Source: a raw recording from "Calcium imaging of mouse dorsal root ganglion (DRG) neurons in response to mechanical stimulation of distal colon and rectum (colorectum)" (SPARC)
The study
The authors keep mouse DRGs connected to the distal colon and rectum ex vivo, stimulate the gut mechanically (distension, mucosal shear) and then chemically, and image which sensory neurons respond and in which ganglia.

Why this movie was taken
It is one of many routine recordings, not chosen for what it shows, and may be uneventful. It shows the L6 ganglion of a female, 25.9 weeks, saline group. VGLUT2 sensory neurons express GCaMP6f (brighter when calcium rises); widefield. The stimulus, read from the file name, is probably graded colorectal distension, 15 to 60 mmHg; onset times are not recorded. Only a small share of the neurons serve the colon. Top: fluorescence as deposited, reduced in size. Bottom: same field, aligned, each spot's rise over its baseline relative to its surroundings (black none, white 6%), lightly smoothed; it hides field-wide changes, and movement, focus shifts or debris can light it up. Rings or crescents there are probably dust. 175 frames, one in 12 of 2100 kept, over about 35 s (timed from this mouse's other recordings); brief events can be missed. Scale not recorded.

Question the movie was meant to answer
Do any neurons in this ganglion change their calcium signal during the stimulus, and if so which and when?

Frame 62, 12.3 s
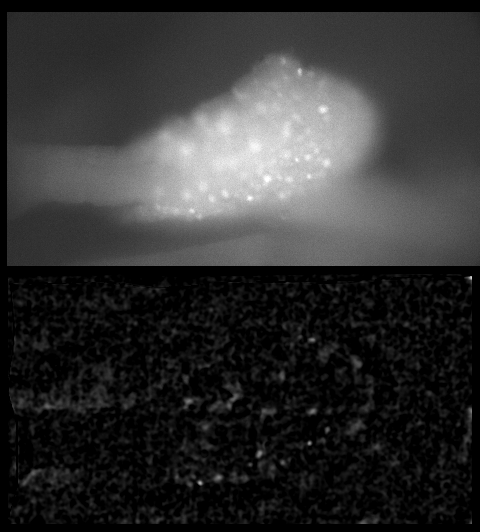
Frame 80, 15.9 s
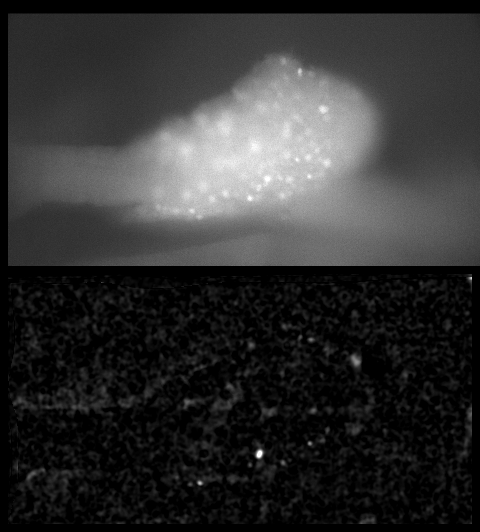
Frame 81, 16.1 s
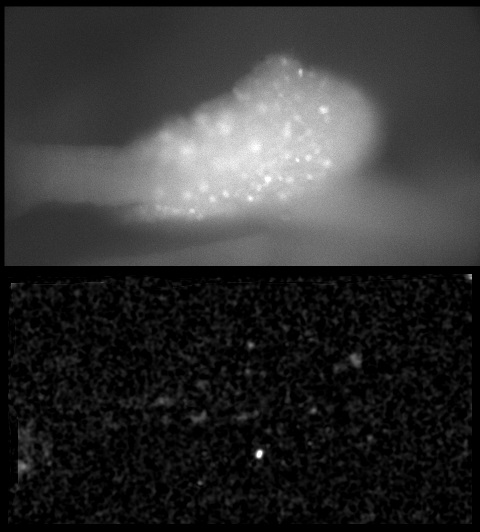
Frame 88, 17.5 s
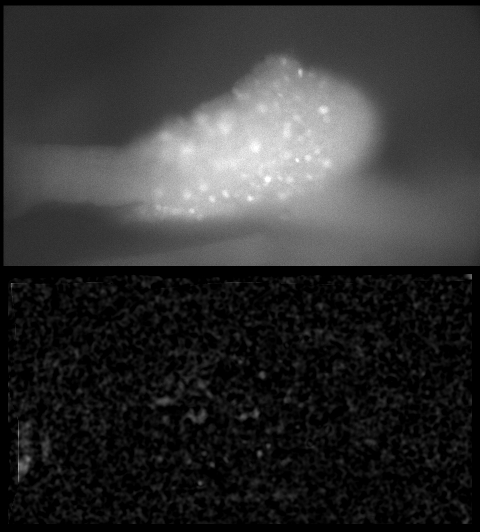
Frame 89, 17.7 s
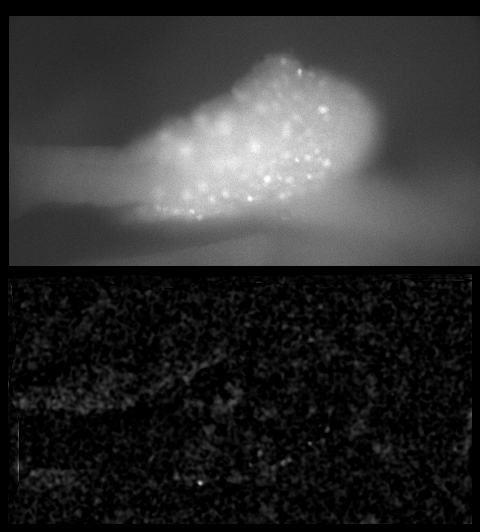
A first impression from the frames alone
A stretch-driven neuron responds to pulls 2, 3 and 4, with its delay falling from over 2 s to about 0.6 s. Seen: the soma ramps, plateaus and decays in three successive pulls while the tissue is nearly still. Half-rises come near 13.5, 18.3 and 24.7 s, with decay after each release. The shift in position alone does not light it, because it is at background just after the jumps at 17.7 and 24.1 s. Known: GCaMP6f integrates spikes, so a higher firing rate shortens the time to half-rise. Inference: a slowly adapting afferent is driven above threshold earlier in the later steps. The delay drops once and then stays the same in pulls 3 and 4. That could mean drive saturates, or that the second step sensitised the ending or pre-stretched the gut wall, rather than simple pressure coding.

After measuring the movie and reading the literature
Gut-stretch neuron brightens faster in later stretches
One nerve cell that probably senses stretch of the mouse bowel brightened slowly in the second of four stretches but quickly in the third and fourth, which could mean that stronger stretch drives it harder or that the earlier stretches primed it.

The cause cannot be settled here: pressure always ascends, no pressure trace exists, and equal or descending steps were not opened. What is seen is secure for one neuron.

A small soma near the lower edge of this L6 ganglion behaves like a colorectal stretch afferent. Four tissue shifts of 5.03 s match the published 15, 30, 45, 60 mmHg protocol. In raw fluorescence it gives brief transients in step 1, climbs slowly in step 2 and jumps to plateau in steps 3 and 4. Half-rise falls from about 2.1 s to 0.58 and 0.48 s; step 2 is slower than step 3 under 54 of 54 analysis choices, though halving the frame rate shrinks the gap to 0.2 s in one phase. Decay constants are 0.6-0.9 s. Of 86 somata, this one alone ramps within step 2 and decays after its release, so movement is a poor explanation.

The first reader's account needs changes. Pull 1 is not silent. The step-2 'delay' is mostly slow build-up. First-second slopes are 2, 3, 14 and 19 levels per second, so drive may still grow after step 3, although the half-rise difference there is below one frame.

In the same ganglion's Lyr3 movie the target spot is silent in steps 1-2, slow in step 3 (1.65 s) and fast in step 4 (0.53 s). Selecting cells by decay rather than rise, 8 cell-recordings in four movies have two consecutive effective steps; the first is slower in 6, equal in 2, faster in none. The target counts twice, and all come from one mouse.

I favour ordinary intensity coding at about 50%: sparse spikes near threshold, faster summation above it. The lab's earlier paper says threshold stimuli evoke only a few spikes over seconds. Evidence against is real. One Lyr3 neuron speeds up from 1.83 to 0.43 s while its rise shrinks from 15.9 to 4.3 levels; another loses slope with each step; a Lyr1 neuron slows in its last step. Brief priming or wall creep, about 20% each, therefore stay open. Creep is visible in tissue displacement, but in Lyr3 step 3 one neuron is fast while the target is slow, so no single shared lag explains both. The target's slope follows displacement (rho 0.86, eight dependent points), yet another neuron breaks that rule between runs.

The source paper classes neurons by which steps they answer; its searched text has no onset-time analysis, its figures were unavailable, and it warns against reading activity from GCaMP rate. What remains new is one rise-time comparison of a familiar kind. Repeated equal steps at full frame rate would decide.

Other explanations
1. Short-lived priming by the preceding step, with or without adaptation (about 20%). For: first effective step slower in 6 of 8 cell-recordings, and cells that get faster while their response shrinks. Against: target slopes grade with all four steps; lasting sensitisation is disfavoured because in Lyr3, if recorded later, the target needed a later step. Decisive test not available.
2. Gut-wall creep or preloading (about 20%). For: displacement before steps 2, 3, 4 is 2.2, 5.8, 7.2 px and creeps from 13.0 to 15.3 px in step 2. Against: most displacement is done by 0.6 s; in Lyr3 step 3 one cell is fast (0.68 s) while the target is slow (1.65 s), so no single shared lag. Ganglion shift is only a proxy for gut wall strain.
3. Residual calcium or indicator nonlinearity (about 7% as main cause). Starting level before steps 3 and 4 is 5.5 and 3.1 against 3.0 in step 2, the step-2 value including the first shifted frame. Small for the target, larger for cells that do not return to baseline, whose half-rises are less reliable.
4. Movement, focus or dust (about 3%). Neighbours step at once and do not decay; target is not raised just after the jumps at 17.7 and 24.1 s; it is a soma in raw images.

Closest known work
Nearest: PMC6513768 (opened). Same lab, preparation, indicator and ascending 5-s steps; 791 neurons; Fig. 3B caption: graded distension recordings. States that colorectal afferents at threshold fire only a few spikes over seconds and that summed fluorescence is a proxy for rate. Left as new here: only the step-by-step rise-time comparison in one neuron and a few neighbours; I saw none in the parts read.
PMC7991386 (opened): source paper, as above.
PMC3791392 (opened, passages): maintained colon stretch gives maintained calcium discharge in rectal afferent endings; no graded latency found.
PMC13254814 (opened, passages): bladder afferents; faster filling raises firing, not threshold; some units fire sporadically then rise sharply.
PMC3380032 (not opened, abstract only): muscle spindle firing rises with stretch length and speed.
PMC7712199 (opened, passages): viscoelastic colon models, no neurons in the passages read.

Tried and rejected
Movement: rejected for the target (86-soma null, neighbours, residual registration). Display clipping of the bottom panel: raw fluorescence used, not clipped. Could processing create it? The top panel is resized and aligned, 8-bit, single kept frames (no time averaging that could lag); alignment errors would give steps, not ramps. One frame in 12 limits timing to 0.2 s; halving the sampling keeps step 2 slowest but shrinks the gap to 0.2 s in one phase. 'Second step is slow' as a fixed rule: rejected by Lyr3. Displacement as universal predictor: rejected, (101,325) does not respond clearly at 16-18 px in main step 3 but fires at about 13 px in Lyr3 step 2. Not testable: single spikes, true onset delay, priming against intensity, other mice.

